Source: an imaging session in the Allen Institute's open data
# Inhibitory neurons of visual cortex surge together while two groups among them trade places

In this mouse's primary visual cortex, inhibition was rarely still. With no sign of pictures driving them, inhibitory neurons from just under the surface to a third of a millimetre down rose and fell together every few seconds. Within that common movement, two intermingled groups pulled in opposite directions. One stayed active for long stretches. The other came on in short episodes, often just as the first dropped out. About half of these exchanges came with a brief jolt of the brain, probably caused by the animal moving. The remaining cells sometimes rose and sometimes fell, so total activity was a poor guide to which group was on.

These observations come from 393 neurons in one mouse, followed for only 139 seconds. They describe ongoing activity and say nothing about responses to pictures or about learning.

## The cells and the experiment

Cortical inhibitory neurons release the transmitter GABA and fall into a few families. Parvalbumin (PV) cells inhibit the cell bodies of excitatory neurons, and somatostatin (SST) cells inhibit their dendrites. Cells that make vasoactive intestinal peptide (VIP) mainly inhibit other inhibitory cells. Neurogliaform cells, common in layer 1, spread a slow inhibition around them. VIP cells tend to be small and concentrated in upper layer 2/3, whereas PV and SST cells become more common deeper down. All this is established background.

The mouse, a female nearly five months old, made the calcium indicator jGCaMP8s in inhibitory neurons of all families. The label does not tell the families apart, so every assignment to a family below is a guess. A two-photon microscope followed eight stacked planes, each 400 µm square, about 11 times a second. They ran from layer 1, at 41 µm, to about the border of layer 4, at 327 µm. "Upper" cells here are the 189 at 41–182 µm, and "lower" cells are the 204 at 217–327 µm. Fluorescence is a blurred measure of firing and is given as a percentage above each cell's baseline.

The mouse was head-fixed on a running disc for a 75-minute session. For an hour of it, it could earn rewards by licking when a flashed picture changed, and it caught 54 of 186 changes. The short stretch of cellular signal that survives cannot be placed within that session. The cells carry no trace of the flash rhythm, and their activity does not convincingly match any part of the running record. The stretch may be a separate brief recording made before the task. It is treated here as spontaneous activity, with the state of the screen and the animal's behaviour unknown.

Two other things can masquerade as firing. One is the glow of the surrounding mesh of axons and dendrites, called neuropil. The other is vertical movement of the brain. Some cell bodies straddled two planes, and although each is counted only once, they gave a useful gauge of movement: when the tissue shifts, one view of the cell brightens as the other dims. Movement measured this way accounted for nearly a tenth of a typical cell's fluctuation.

## Most cells share brief surges

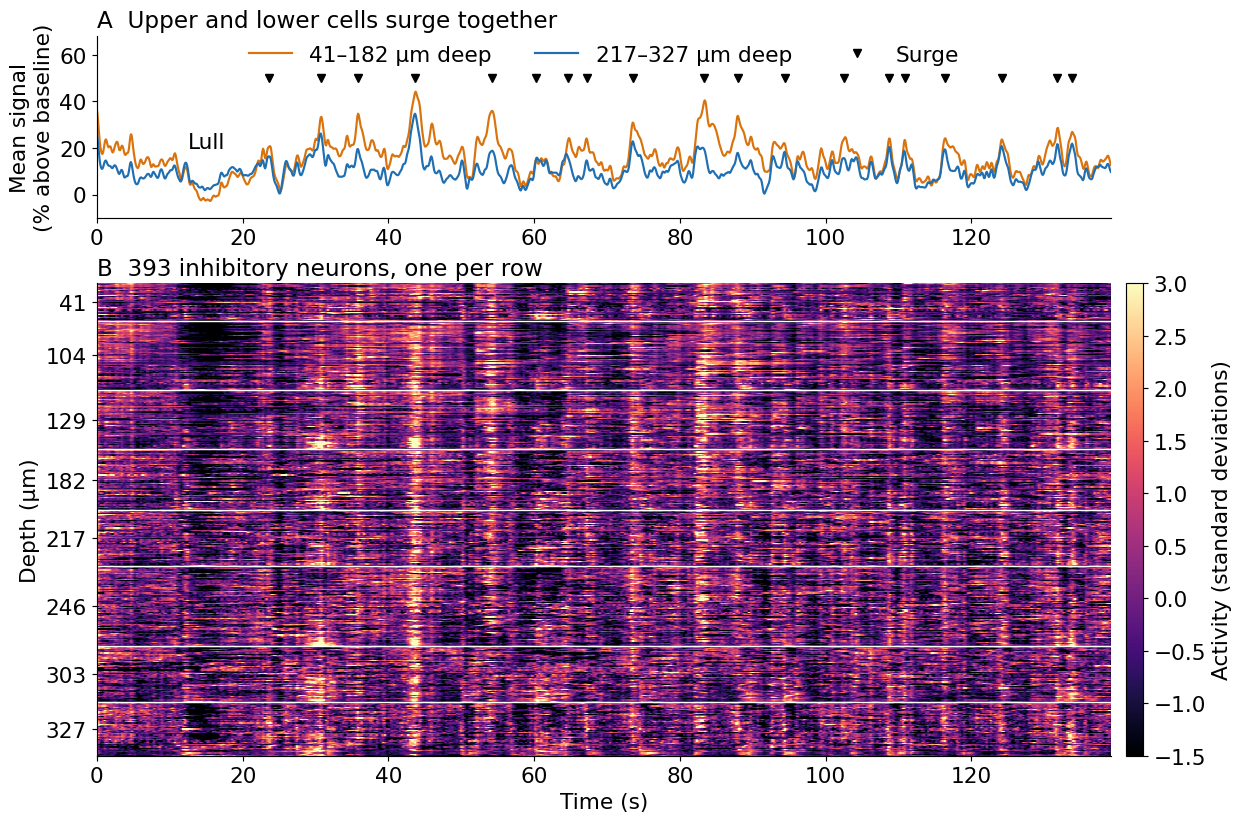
The population surged 19 times, typically 6 seconds apart, for about 1.7 seconds each time (triangles in panel A). Surges came in graded sizes, so a stricter or looser definition gives between 17 and 31. In a typical surge the average signal climbed by 10 percentage points. About 79% of cells rose, and 40% rose by more than their own standard deviation. When each cell's record was slid in time relative to the others, no surges remained.

Of the 393 cells, 348 (89%) followed the average of the other planes more closely than chance allows, and almost none opposed it. The upper and lower populations correlated at 0.84, on a scale where 1 means identical time courses. The upper cells trailed by only about 40 milliseconds, less than one imaging frame. At this resolution a surge arrives at all depths nearly at once.

Individual cells kept much of their independence. The average pair correlated at 0.19, and the common rise and fall made up 23% of all fluctuation. That one pattern predicted about 15% of the cells' fluctuation in held-out stretches of time, whereas twenty shared patterns predicted 38%. Neuropil may inflate the sharing. When the surrounding glow was subtracted in full, the pair correlation fell to 0.10 and the share of followers to 70%. However, the quarter of cells that stood out most clearly from their background still correlated at 0.22 under the same treatment.

The likely cause is shared excitation. In other mice, the summed spontaneous activity of PV cells follows that of nearby excitatory cells with correlations of about 0.5 to 0.6 (Dipoppa et al., 2018). The surges may thus be the inhibitory reflection of surges in the unseen excitatory network. Changes in arousal or running could drive both, and cannot be excluded here.

## Activity is dense, and can fall as well as rise

Almost no detected cell was silent, though silent cells are dim and may have been missed. The typical cell produced six clear calcium transients a minute, or four to ten under stricter or looser definitions. A transient lasted about 1.8 seconds and rose by about 33 percentage points, so it probably reflects a spell of faster firing rather than one spike. At a typical moment, the most active tenth of the cells carried only about a third of the summed signal.

Skewness, which is high when a cell is usually quiet and occasionally very active, had a median of 0.47. Dipoppa and colleagues, using an older indicator, found that about half of excitatory cells exceed 2.7. Only two cells here did.

One lull showed how much standing activity there was to lose. From about 13 to 17 seconds, 84% of cells fell below their usual level. At 104 µm, 56 of 58 cells fell, and the median cell there dimmed by 21%. Lower cells dimmed by only 7%. The lull came just after a jolt of the brain, but most cells seen in two planes dimmed in both, which a shift of focus would not do. This was a single event, but it suggests that many of these neurons fire continuously. Continuous firing would let them both add inhibition and withdraw it.

## Two groups pull in opposite directions

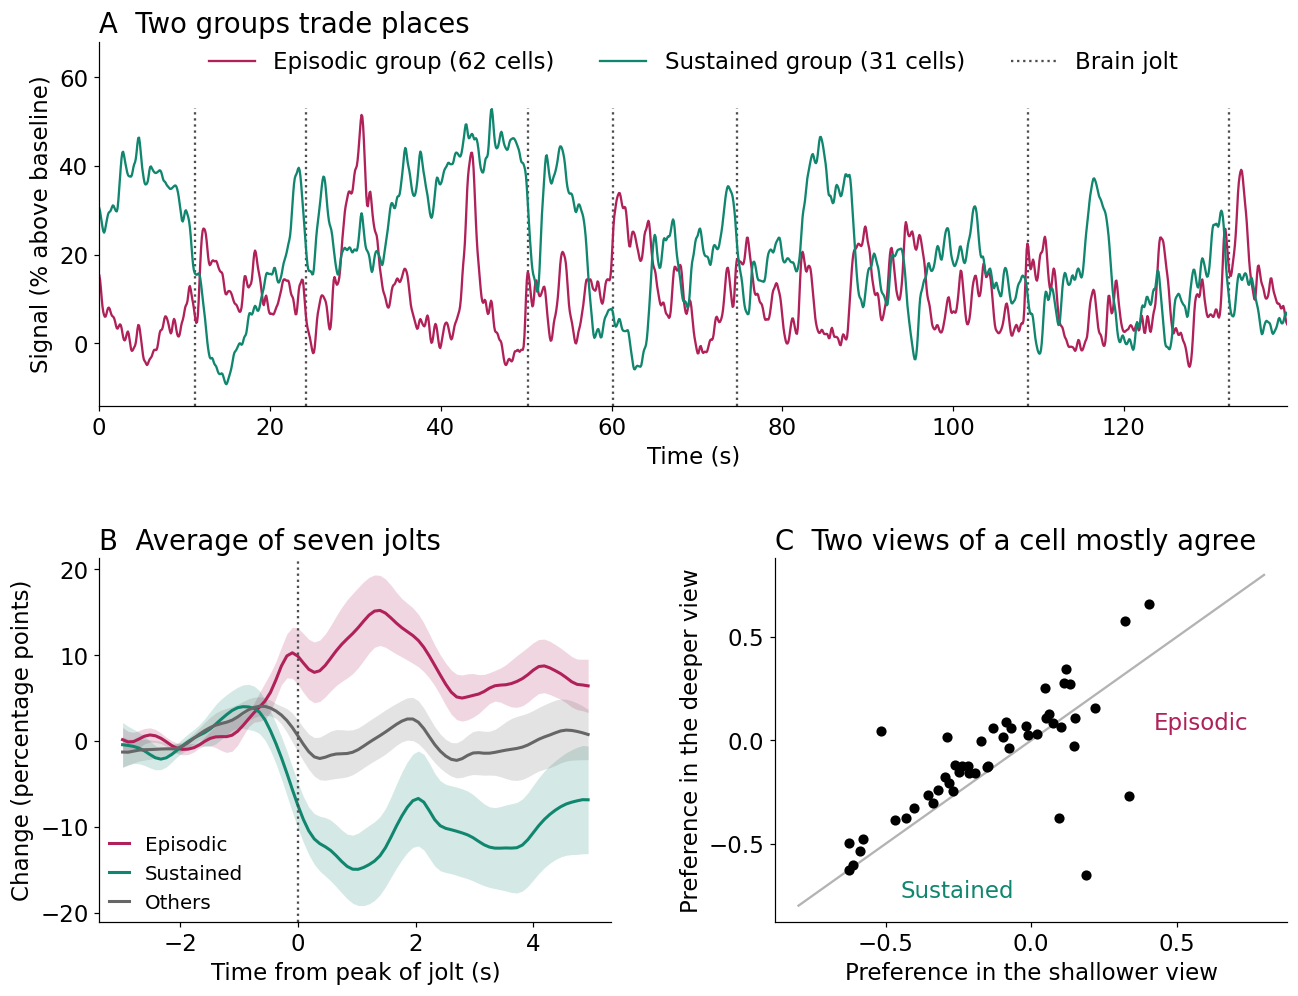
The second strongest pattern, about 10% of all fluctuation, set some cells against others. Preference for one side or the other was graded, with most cells in between. At one end were 62 cells (16%), called episodic here, which rested low and came on in bouts. At the other were 31 cells (8%), called sustained, which stayed high for seconds and then dropped (panel A). The balance swung towards the episodic group 12 times, typically for 2.5 seconds.

The division held up over time. The 40 cells at each extreme in one half of the recording stayed apart in the other half. There, pairs within a group correlated at 0.20 to 0.38, and pairs across groups at close to zero. The two group averages were nearly unrelated, whereas two random sets of 40 cells correlated at about 0.9.

The opposition is relative, because both groups also joined the common surges, and sometimes peaked together. With that common drive set aside, they mirrored each other, at −0.78 in one half and −0.89 in the other. Random groups rarely went below −0.6. The mirror relation was about the same with no neuropil subtraction and with full subtraction.

Vertical movement can fake such a split by bringing some cells into focus and taking others out. If that were the explanation, a cell seen in two planes should tend to join opposite groups in its two views. Instead, 49 cell bodies that lined up in neighbouring planes mostly showed the same preference in both, with a correlation of 0.71 (panel C). The few that disagreed may be separate cells lying one above the other.

The groups were intermingled, and a sustained cell typically had an episodic cell about 60 µm away. But episodic cells were unevenly spread. They made up 24% of the cells in one half of the field and 6% in the other, and 27% of the two deepest planes against 12% elsewhere. Sustained cells occurred across the field and at nearly every depth, most often at 104 µm, and were brighter against their background.

Other work offers two mechanisms. VIP and SST cells inhibit each other, an arrangement that can make a seesaw (summarised by Millman et al., 2020). Inhibitory subtypes also lie along a molecular axis that predicts whether they prefer aroused or resting states. Types at opposite ends are negatively correlated, possibly because they carry different acetylcholine receptors (Bugeon et al., 2022). A reasonable guess is that the sustained group includes arousal-loving cells such as VIP cells, and that the episodic group includes SST or PV cells. A simple VIP-against-SST reading is not assured, since running excites both families in front of a grey screen, although it mildly suppresses SST cells in darkness (Dipoppa et al., 2018).

## The exchange often comes with a jolt of the brain

Seven times, the tissue shifted abruptly in depth and largely returned, typically within 0.8 seconds. The two groups began to separate as the jolt developed, were well apart by its peak, and stayed apart after it had passed (panel B above, where shading shows the standard error). From 1 to 2.5 seconds afterwards, episodic cells were about 12 percentage points above their earlier level and sustained cells were 11 points below theirs. The other 300 cells had no consistent direction. Their mean change was one point, but it ranged from a fall of 8 after one jolt to a rise of 8 after another, nearly the size of a surge.

The balance moved towards the episodic group after six of the seven jolts. Sliding the same seven time points elsewhere in the recording never gave so large a difference. Groups identified only from periods away from the jolts showed the same exchange, with a rise of 11 points and a fall of 7.

Some optical contribution is possible, since the tissue did not return exactly to its earlier position. But cells with two views tended to change alike in both after a jolt, with a correlation of 0.62, which points to a real change in calcium. Jolts were also not required: half of the 12 swings towards the episodic group came without a clear one.

The jolt is probably a marker of behaviour rather than a cause. This mouse ran for 86% of the session, with frequent brief stops, and an abrupt stop or change of posture could both move the brain and alter its state. A stop would fit the fall of the sustained group, because VIP cells are known to be more active during running. That reading is a guess resting on seven events.

## Slow cells are concentrated near the surface

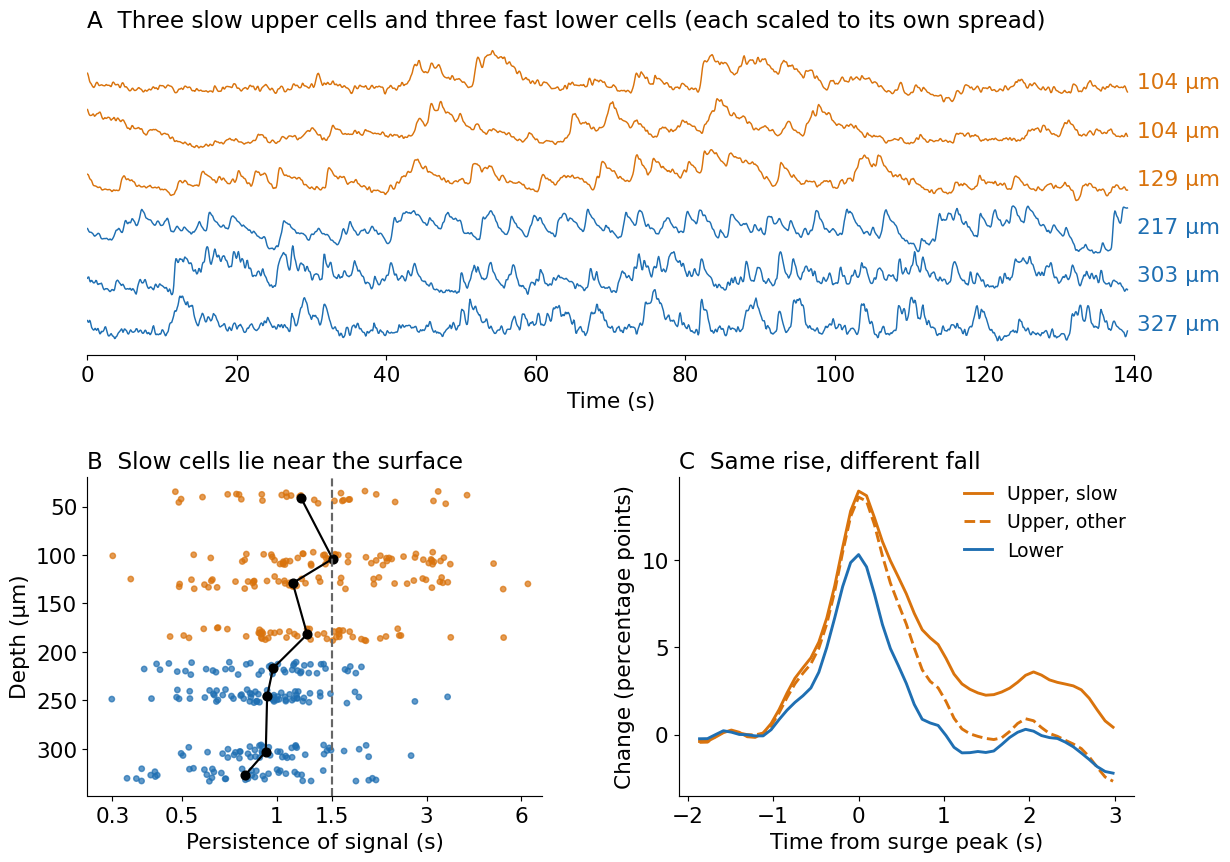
Cells differed in how long their signal lingered. Persistence, the delay over which a signal loses half its resemblance to itself, had a median of 1.3 seconds in upper cells and 0.9 seconds in lower cells. The clearest difference lay in the slow tail. Persistence exceeded 1.5 seconds in 42% of upper cells but only 9% of lower cells (dashed line in panel B; the black line joins the medians).

Slow cells rose with the others in a surge but let go later (panel C). One second after the peak, slow upper cells still held 31% of their rise, while lower cells were back at their starting level. Slowness was linked to the two groups as well: 55% of sustained cells were slow, against 11% of episodic cells. Size was a weak guide. Between 104 and 182 µm, 49% of cell bodies under 13.5 µm across were slow, against 21% of the few larger ones, but the smallest cells were no slower than middling ones.

The depth difference narrowed among cells equally bright against their background, to 29% against 10%. It also narrowed with full neuropil subtraction, to 44% against 21%. Slowness was not wholly fixed. The slow share of upper cells fell from 51% in the first half of the recording to 20% in the second, though they remained slower than lower cells. The single early lull contributed much of this: without it and its recovery, 31% of upper and 6% of lower cells were slow over the recording.

Superficial, slowly varying cells fit the description of VIP cells and their layer 1 neighbours, which respond to slow neuromodulators. The faster cells below would fit PV cells tracking local excitation. Yet lingering calcium need not mean lingering firing. Brighter upper cells were slower, with a rank correlation of about 0.6, as expected if abundant indicator holds on to calcium or if neuropil and noise make dim cells look fast. The upper and lower planes were also imaged through separate light paths. Apparent cell size stepped from about 12 to 15 µm just where the path changed, so optics may contribute to the differences between them. Prolonged firing and slow calcium clearance may both be at work.

## Activity leans from side to side, most clearly in the neuropil

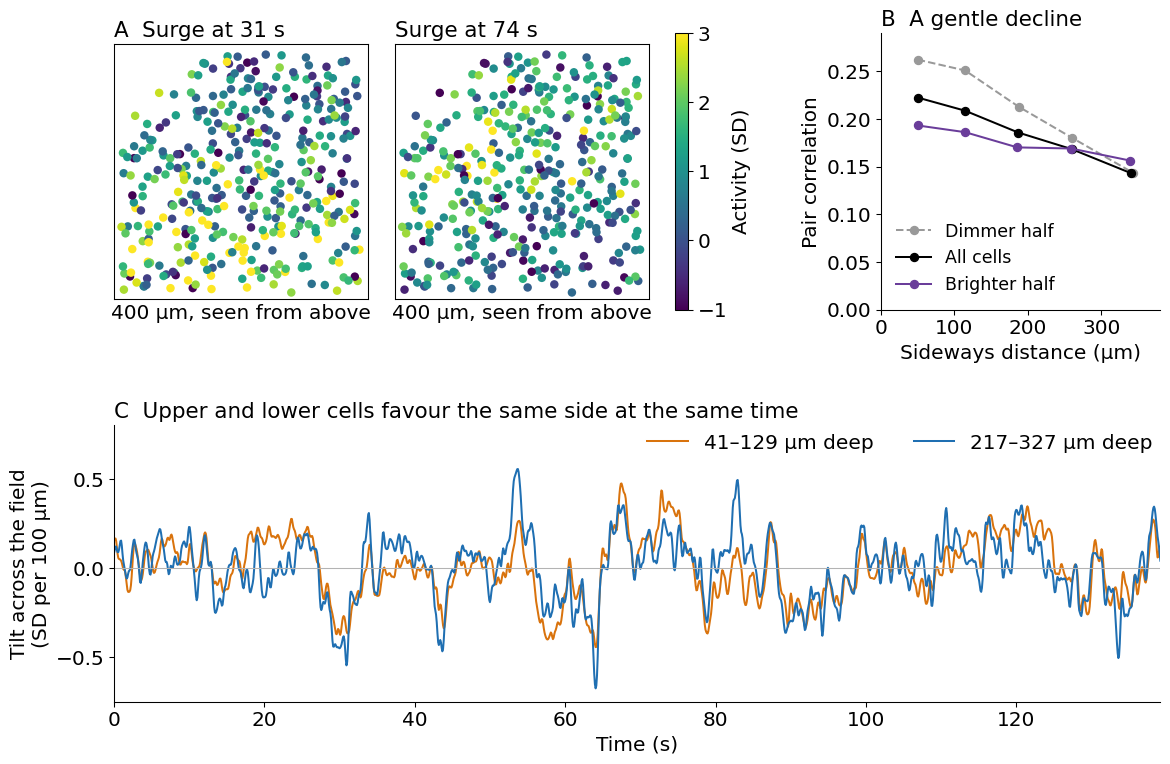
Surges covered the field, but not evenly. Some were stronger on one side, as in the two selected examples in panel A. Similarity between cells declined gently with sideways distance, from a correlation of 0.22 within 75 µm to 0.14 beyond 300 µm (panel B). Vertical distance mattered at least as much. Close neighbours in one plane correlated at 0.27, whereas cells nearly above one another but more than 225 µm apart correlated at 0.15.

The lean of activity across the field changed from second to second, and superficial and deep cells leaned together (panel C). Their tilts correlated at 0.75 along one axis of the field and 0.55 along the other. With cell positions scrambled, the first figure rarely exceeded 0.45. The tilt had little relation to vertical brain movement, but it partly tracked the exchange between the two groups, because episodic cells were commoner on one side.

This finding is the most exposed to neuropil, whose own tilt agreed between depths at 0.95. Among the brighter half of cells, pair correlations fell only from 0.19 to 0.16 with distance, and the agreement in tilt dropped to 0.48. With full neuropil subtraction as well, it dropped to 0.30, no longer clearly above chance. The tissue does seem to have broad, shifting patches of activity that run through its depth, although local changes in blood flow could add to them. Cell bodies may follow those patches more weakly than the overall numbers imply.

A probable mechanism is that interneurons gather input from excitatory cells around them, whose activity is itself linked vertically through the layers. Cells that listen mainly to distant or neuromodulatory input would be less tied to place.

## What the cells suggest about the circuit

In this short sample, inhibitory activity varied in amount, in composition and, more weakly, in location. Common surges set the amount through the whole imaged depth. A graded opposition between intermingled cells set the composition, and near the surface a slow set of cells carried calcium from one surge towards the next.

Different inhibitory families contact different parts of excitatory neurons. An exchange between them could therefore move inhibition between dendrites, cell bodies and other interneurons within about a second, whether the population average rises, falls or holds steady. Whether the exchange seen here does so depends on the molecular identity of the two groups, which this recording does not reveal.

## Sources

Bugeon et al. (2022), "A transcriptomic axis predicts state modulation of cortical interneurons", Nature, PMC9279161.

Dipoppa et al. (2018), "Vision and locomotion shape the interactions between neuron types in mouse visual cortex", Neuron, PMC5946730.

Millman et al. (2020), "VIP interneurons in mouse primary visual cortex selectively enhance responses to weak but specific stimuli", eLife, PMC7591255.

